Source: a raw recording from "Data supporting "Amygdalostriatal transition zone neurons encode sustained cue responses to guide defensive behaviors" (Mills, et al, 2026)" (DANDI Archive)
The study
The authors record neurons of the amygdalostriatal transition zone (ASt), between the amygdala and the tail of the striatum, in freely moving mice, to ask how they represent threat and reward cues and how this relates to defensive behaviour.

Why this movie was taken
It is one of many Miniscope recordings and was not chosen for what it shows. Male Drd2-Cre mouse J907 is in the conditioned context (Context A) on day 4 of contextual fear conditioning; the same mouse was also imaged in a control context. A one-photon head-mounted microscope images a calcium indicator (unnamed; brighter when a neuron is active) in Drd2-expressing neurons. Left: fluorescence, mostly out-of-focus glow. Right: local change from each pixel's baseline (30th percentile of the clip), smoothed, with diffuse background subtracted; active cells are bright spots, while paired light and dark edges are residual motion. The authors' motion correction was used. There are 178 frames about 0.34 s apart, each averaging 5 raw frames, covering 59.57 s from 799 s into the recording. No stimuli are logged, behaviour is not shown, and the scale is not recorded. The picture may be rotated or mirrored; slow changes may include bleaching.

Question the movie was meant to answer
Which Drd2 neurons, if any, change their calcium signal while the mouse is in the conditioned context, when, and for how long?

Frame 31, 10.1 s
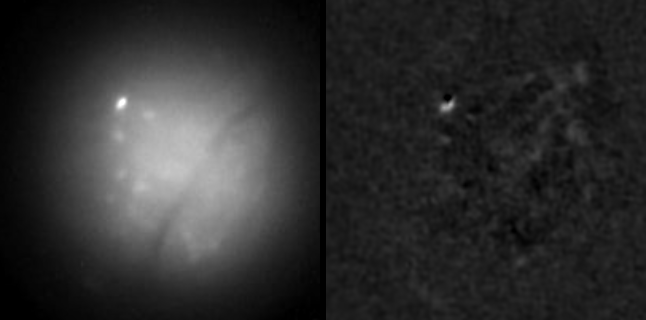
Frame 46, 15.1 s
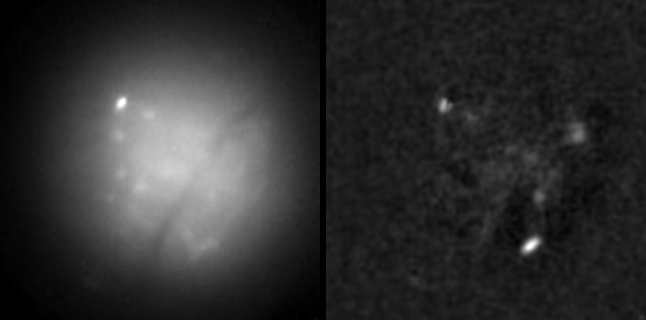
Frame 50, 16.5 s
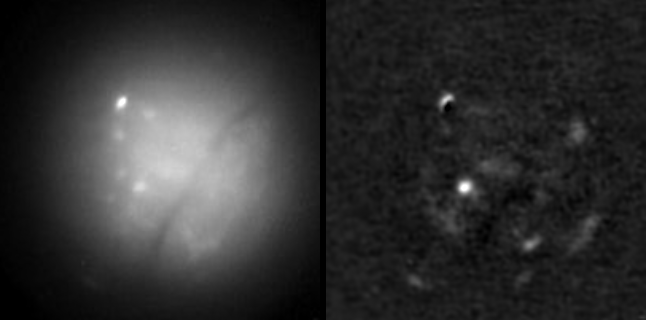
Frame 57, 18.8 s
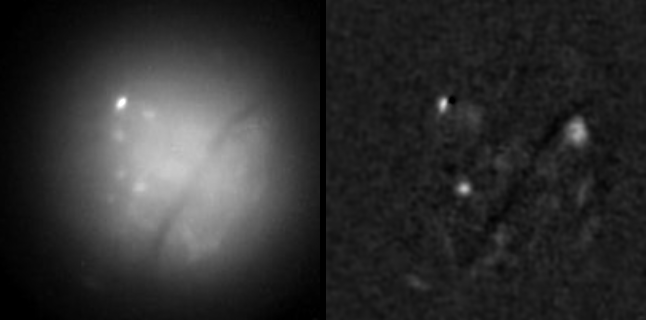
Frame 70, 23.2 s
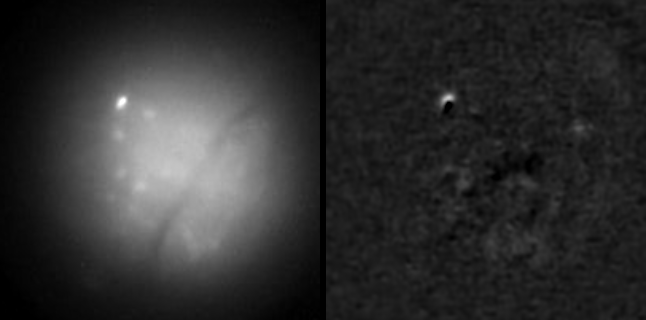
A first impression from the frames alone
One edge site swings both below and above baseline, and dark phases come shortly before bright ones. Seen: the same patch is dark at 8.4 s and bright from about 10 to 23 s. It is dark again, round and slightly two-lobed, at 37.4 s, ring-like and bright at 39.0 s, and bright at 40.7-42.4 s. It is dark once more from about 48.8 to 51.5 s, with a faint bright trace at 53.2 s. The notes treated the dark episodes as vessel or background changes and the bright ones as a probable out-of-focus neuron, without linking them as one site. Inference: a tonically active, out-of-focus neuron that pauses and then rebounds would look like this. A vessel segment or focus wobble that alternately hides and reveals fluorescence would too. Three dark-to-bright sequences are too few to establish an order.

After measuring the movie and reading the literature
One busy spot; dark phases are its troughs
A blurred spot beside a blood vessel brightens repeatedly like an active cell or small group of cells, and it looks dark in between largely because of how the display sets zero and subtracts background; a distinct pause before each brightening was not shown, though a small one is not ruled out.

Two limits come first. Only one minute of the session was available, without behaviour or the authors' extracted traces, so an order of events over the session cannot be tested. And one measure went against my reading: using a footprint from the control movie, 4 of 6 pre-rise values fell further than no-pause simulations with white noise (main movie P = 0.052 with real noise).

The reader joined dark and bright patches beside the vessel into one site. That holds for two of three dark episodes, which centre under 2 px from the bright phases; the 8.4 s patch is broader and shifted about 6 px toward the vessel. The same site is active in the same mouse's control-context movie (1 of 1) and varies far more than 250 blank positions. Rises are faster than falls in both movies. Shift and focus explain little, and vessel contrast at most about a tenth of the variance. A repeatedly active, out-of-focus source is the simplest account; that it is a neuron, and how many, is inference.

The darkness depends strongly on processing. Rebuilding the panel, time below -0.4 falls from 39% with the 30th-percentile baseline to 10% with the 1st, and to none when local background subtraction is also removed. So the averaging and display steps could produce it, but the baseline alone does not. At three dips (6.7, 37.1, 51.5 s) raw site brightness rises while its surround rises more; only 8.4 s is an absolute fall.

The order depends on definition: 4 of 4 dips or 5 of 5 dark stretches precede a rise, but 2 of 4 with a fixed threshold, and 0 of 2 in control. Synthetic sources without pauses, put through the same pipeline at blank positions, give 29-33%, close to the site's 2 of 6; dips as deep occur in 89-98% of runs. The largest rise here starts above baseline. With one template for site and blanks, none of four testable rises falls below the no-pause 5th percentile (P = 0.146 main, 0.563 control), although all three main values are negative and lie at the edge of a simulated pause.

The source paper reports no context effect in Drd2 neurons; CNMF-E work describes such background contamination. I judge this an ordinary active source whose dark phases are mainly processing effects, about 75% likely, with a small pause not excluded.

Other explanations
(1) Tonic neuron pausing then rebounding: about 10%. For: the residuals above, and 4 of 4 or 5 of 5 sequences under two definitions. Against: a check (0 of 4 residuals below the no-pause 5th percentile); 2 of 6 sequences, as without pauses; largest rise starts above baseline. The pause simulated was 2 s and 30% of amplitude; smaller ones are not excluded.
(2) Vessel absorption or dilation as main cause: about 6%. For: correlations with vessel contrast of -0.21 to -0.28, -0.31 frame to frame; 8.4 s patch extends toward the vessel. Against: round footprint; at most about 8-10% of variance; control r = -0.26.
(3) Image shift or focus: about 2%. Correlations -0.02 to 0.20 (bright-cell vertical position 0.18-0.20), focus 0.09-0.10.
(4) Background and neighbour changes as the main cause of both phases: about 7%. For: raw brightness rises at three dips; a neighbour flares at 51.5 s. Against: bright phases far exceed blanks, and troughs persist with one-sided rings.

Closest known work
Nearest opened: PMC5871355, CNMF-E. Same: out-of-focus fluorescence, vessels and global fluctuation move on neuronal timescales and corrupt local signals; activity is modelled as non-negative above a constant baseline. Differs: does not treat a percentile-baseline display. Nothing biological is left as new; what remains is this site's own diagnosis. 
PMC13592531 (opened in part): same data, context comparison only. 
PMC9643681 (opened): Miniscope transients in dorsolateral striatum; traces with continuous baseline shifts were removed. 
PMC12871142 (abstract): striatal acetylcholine dip-rebound; different signal and cells. 
PMC8815790, PMC5823956 (abstracts): background contamination of calcium traces.

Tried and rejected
Could not be run: whole-session trace, authors' CNMF-E output, behaviour alignment. 
Claims from my first version narrowed: the cross-movie correlation between active fraction and depth below zero (r = -0.65 to -0.87) is no longer used as support, because both measures come from the same trace and some sources are motion edges or vessel. The 'shared floor' of four troughs spans 2.5-3.4 units and cannot separate silence from a steady low level. 
Vessel, shift, focus and global-brightness correlations: weak. First shot-noise simulation: superseded by full-pipeline injection. My rebuilt panel is deeper than the original (-1.77 versus a clipped -1), so its counts are compared only with simulations through the same code. Four imaging or striatal literature searches found no report of this effect.

